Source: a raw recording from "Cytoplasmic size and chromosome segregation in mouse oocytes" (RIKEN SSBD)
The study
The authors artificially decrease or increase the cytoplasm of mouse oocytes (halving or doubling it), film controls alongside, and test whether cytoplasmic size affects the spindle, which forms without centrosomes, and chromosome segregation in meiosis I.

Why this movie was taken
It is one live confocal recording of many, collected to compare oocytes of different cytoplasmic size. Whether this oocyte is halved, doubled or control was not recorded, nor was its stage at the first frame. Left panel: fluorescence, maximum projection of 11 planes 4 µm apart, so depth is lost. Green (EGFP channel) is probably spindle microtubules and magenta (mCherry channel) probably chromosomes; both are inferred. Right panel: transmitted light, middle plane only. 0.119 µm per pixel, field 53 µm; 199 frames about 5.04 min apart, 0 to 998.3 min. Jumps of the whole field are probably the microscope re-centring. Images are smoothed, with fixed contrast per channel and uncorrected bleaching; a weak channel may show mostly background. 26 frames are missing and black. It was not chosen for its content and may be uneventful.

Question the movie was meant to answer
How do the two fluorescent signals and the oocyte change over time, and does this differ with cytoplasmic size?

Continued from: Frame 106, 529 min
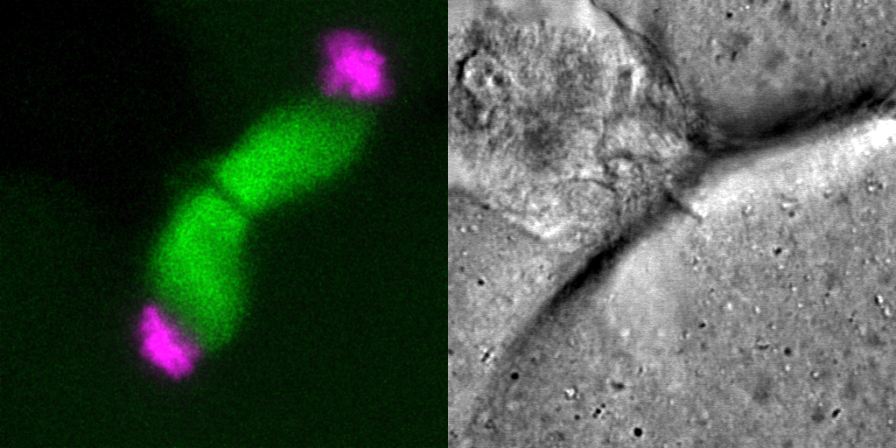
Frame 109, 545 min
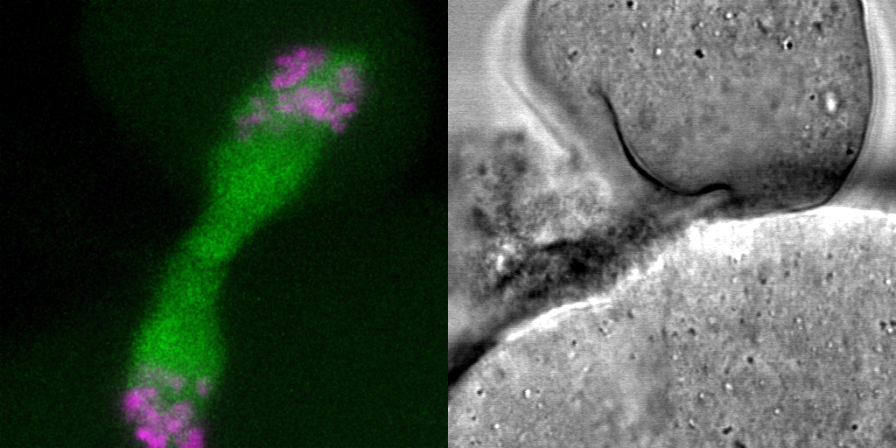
The oocyte appears to be leaving telophase I and starting toward meiosis II. The compact chromosome sets loosen in close succession: the set in the lobe resolves into separate bodies by 534 min, while the one in the main body is still mostly compact and follows by 539–545 min. Microtubule signal now reaches among them, and slightly beyond them in the lobe. With no decondensed nucleus forming, this fits CDK1 reactivation releasing clustered chromosomes while new microtubules assemble around them; mouse oocytes normally enter meiosis II directly, without an interphase (PMC4418673). The short lag suggests a signal shared through the remaining bridge, acting slightly earlier or faster in the smaller compartment.

The old midzone is being remodelled: its dark plate fades, the dense arrays dim and taper, and the neck narrows to between 4 and 5 µm. Midzone disassembly and cytokinetic constriction could both contribute. The bend between the arrays relaxes and the sets lie about 41 µm apart, so the hinge was reversible.

One set sits in a sharply bounded lobe about 40 µm wide, the other inside the main body, supporting my 529 min correction and suggesting an unusually large polar body. The second lobe's disappearance may be retraction or rotation, and the microtubule bridge persists, so abscission is incomplete.

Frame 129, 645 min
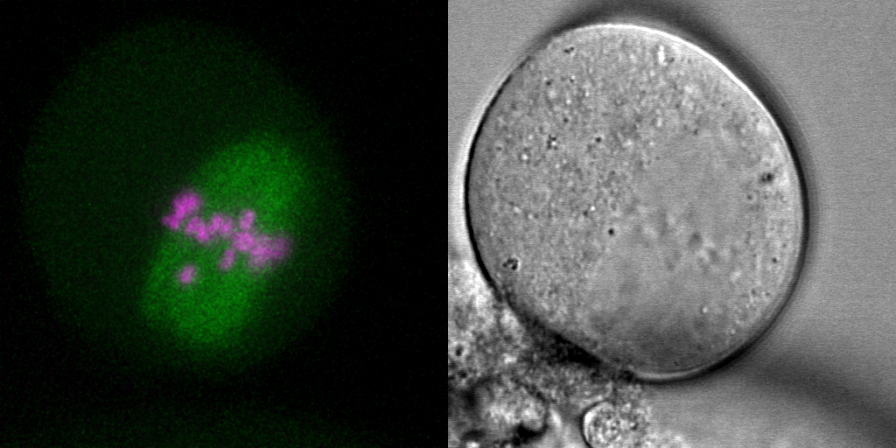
Both daughters of the division have entered meiosis II, each building its own spindle. By 560 min the microtubule bridge is reduced to a barely detectable strand, and two separate arrays carry scattered chromosomes, confirming the transition suspected at 545 min. The larger main cell then leaves the field, so its outcome is unknown.

The followed lobe rounds into a smooth cell about 41 µm across by 645 min, fitting relaxation of division-related cortical forces. It is thus an oversized polar body that probably inherited enough tubulin and CDK1 activity to behave like a small oocyte. Its spindle is bipolar with a band of chromosomes by 580 min, far faster than in meiosis I. In other work, meiosis II cytoplasm contains more of the bipolarizing factor Prc1, so spindles form there without the help from kinetochores needed in meiosis I (PMC7253481). Two pole-side chromosomes persist at 595 min and one at 610 min; by 645 min only one body lies clearly off the plate.

This spindle is about 27–29 µm long and 15 µm wide, against 30–32 by 19 µm at metaphase I, so it is narrower as well as slightly shorter. Less cytoplasm could explain that, but so could the different stage. No anaphase II is visible; CSF/Emi2 arrest is plausible. Full severing remains unproven.

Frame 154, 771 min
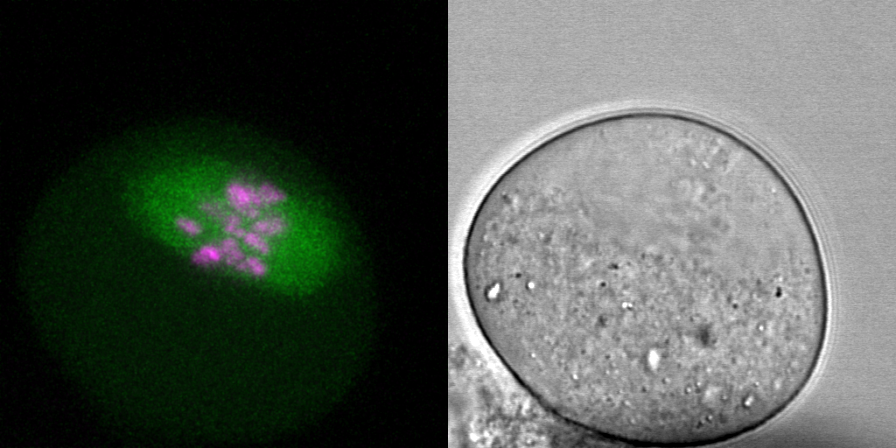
The oversized polar body is holding its meiosis II spindle without dividing, and its chromosomes are not settling into a stable plate. The spindle stays bipolar, about 25–27 µm long, with no separating sets, and slims from about 15 to 13 µm wide. The chromosomes spread widely at 706 min, form a band roughly 6–7 µm deep at 751 min, and loosen again by 771 min, when one body lies clearly to one side. Rotation of the cell contributes, but the spindle shows little matching foreshortening, so some loosening is probably real, from oscillation or unstable kinetochore attachments. The near-alignment I reported at 645 min was therefore not lasting.

Two more hours without anaphase fit Emi2-mediated arrest, although checkpoint signalling from misaligned chromosomes could also contribute.

The spindle remains off-centre, roughly parallel to the nearby cortex, and granules fill the opposite side. Actin-based forces hold meiosis II spindles near the cortex in other mouse oocytes; here that is a guess. No cortical bulge or furrow appears.

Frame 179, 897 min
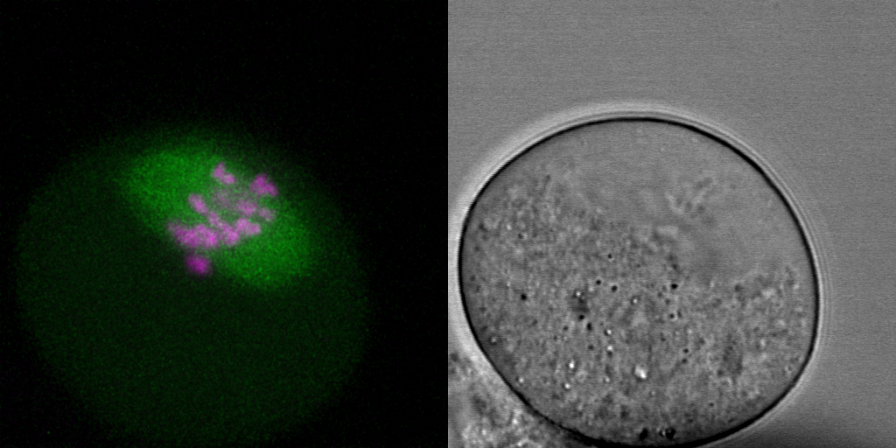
The oversized polar body is still in meiosis II without starting anaphase, more than five hours after its spindle formed. Its spindle stays bipolar and parallel to the nearby cortex, with no separating chromosome sets, bulge or furrow, although it shortens slightly from about 26 to 24.5 µm. This further supports cytostatic arrest, with Emi2 probably restraining APC/C.

Within that slowly shrinking spindle, the chromosomes gather and loosen again. They are still loose at 792 min, form a fairly compact equatorial band from about 812 to 837 min, then spread by 897 min to about 8 µm deep. One body now sits beside the spindle's inner margin, level with the equator rather than near a pole; a body already protruded there at 852 min, so it probably lies at the plate's edge, with weak or lateral kinetochore attachment. A turning cell may exaggerate this spread, but repeated loosening without spindle collapse suggests that microtubule organization is more robust than alignment. Age-related or handling-related loss of cohesion is possible, though sister chromatids cannot be resolved.

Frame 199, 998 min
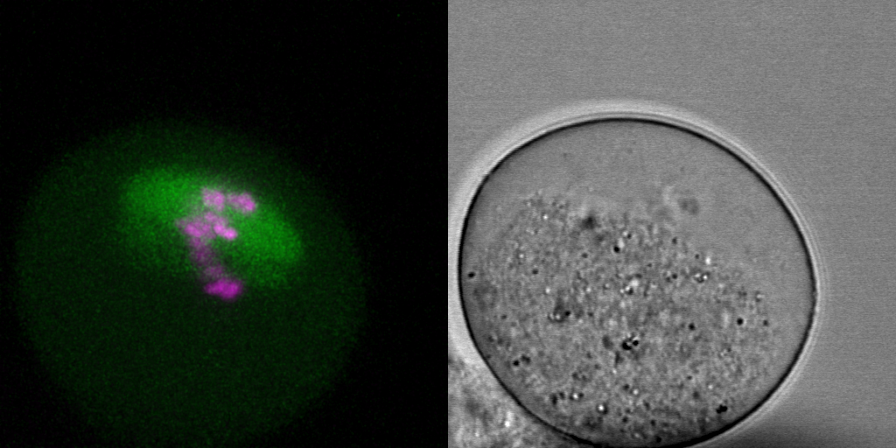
The oversized polar body ends the recording still in meiosis II, with a persistent spindle, no anaphase and a plate that is losing order on its inner side. The chromosomes form a band across the equator at 933 and 963 min, but one body protrudes at 948 min. By 983–993 min a body sits about 2 µm outside the spindle margin, and at 998 min a trail of chromatin leads to one 3–4 µm outside. Weak kinetochore attachment could release them, although a tilted spindle with a dimmer deep side could look similar. The spindle continues its slow shortening, from about 24.5 to 23.5 µm, with slight narrowing too, so it is being lost gradually rather than collapsing; gradual depolymerization or tilt is possible.

The granule-free region over the spindle has a sharper border and is wider than the spindle, with thin rims down both flanks, though its overall area changes little. Actin-driven cortical polarity, maintained by chromosomal RanGTP, could exclude organelles there, although a changed plane contributes.

About seven hours without anaphase supports cytostatic arrest. The unusually large polar body is clear, but the original cell's size class remains unknown, so this oocyte alone cannot link cytoplasmic volume to misalignment.

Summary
A mouse oocyte without centrosomes must build a spindle from cytoplasmic microtubules, attach its bivalents, then divide very unequally. This oocyte lost its nucleus and nucleolus between 50 and 55 min. A microtubule ball formed by 106 min and stretched into a barrel about 35 µm long by 146 min. The bivalents then took nearly five hours to reach the equator while the spindle shortened to about 31 µm, forming their best plate at 429–434 min. That plate loosened at 439 min, and by 444 min anaphase I had parted the homologues, with no laggards seen. The spindle lay parallel to the surface, and the cortex bulged over both chromosome sets. The midzone narrowed from about 11 to 6 µm (454–499 min), then buckled toward the cleft until 524 min. The sets loosened in close succession at 534–545 min and had separate microtubule arrays by 560 min. One set was in a polar body about 41 µm across, which stayed in a meiosis II-like state until 998 min without anaphase, probably through Emi2-mediated arrest. The main cell left the field, so its fate is unknown.

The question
This movie answers the question partly. It shows clearly how the signals change: chromatin around the nucleolus (0 min), bivalents aligned on one bipolar spindle (429 min), separated sets joined by midzone arrays (489–529 min), and a second spindle in the polar body (560–998 min). These sequences also support the inferred marker identities.

It does not answer whether cytoplasmic size matters. The size class is unrecorded, and partial arcs gave diameters from about 60 to 95 µm; arcs beside a cortical spindle misjudge size, since one intact cell in a sister recording also reads anywhere from about 51 to 71 µm. A halved oocyte is therefore not supported, and the wide early arcs and long spindle would fit a larger cell. In meiosis II the spindle was slightly shorter (27–29 against 30–32 µm at metaphase I) and narrower, which fits size scaling but confounds volume with stage. Accurate segregation is unproven, because chromosomes could not be counted.

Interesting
1. The oocyte cut off a polar body about 41 µm across, against 23–25 µm in two sister recordings. One of those also began anaphase parallel to the surface with cortical bulging, yet soon had one spindle half in a small protrusion; here the spindle stayed lying under two lobes for over an hour. Its length (31–36 µm, against 22–25 µm in clear side views of two sister spindles) may matter: in other oocytes, long spindles that move slowly after anaphase onset furrow one-sidedly and make large polar bodies (PMC7341875). I am fairly sure of the absolute size, not of its proportion to the oocyte or its cause. Whole-cell imaging with membrane and actin markers, plus formin-2 or Arp2/3 perturbation, would test it.

2. The polar body built a bipolar spindle with banded chromosomes within about 45 min of its set loosening (534–580 min), against hours in meiosis I. Inherited MTOCs and tubulin, or meiosis II cytoplasm richer in Prc1 (PMC7253481), could explain this. Small polar bodies in two sister recordings also formed microtubule arrays, so large size is probably not required to begin. The speed is clear; the mechanism is a guess. Pericentrin labelling and a CDK1 sensor could test it.

3. Its plate repeatedly formed and loosened while the spindle persisted but shrank slowly from about 28 to 23 µm, ending with chromosomes trailing outside it (706–998 min). Weak kinetochore attachment, microtubule loss or lost sister cohesion is possible. I am moderately sure, since tilt exaggerates the spread. Kinetochore tracking in 3D, cold-stable fibre assays and chromosome spreads would distinguish these.

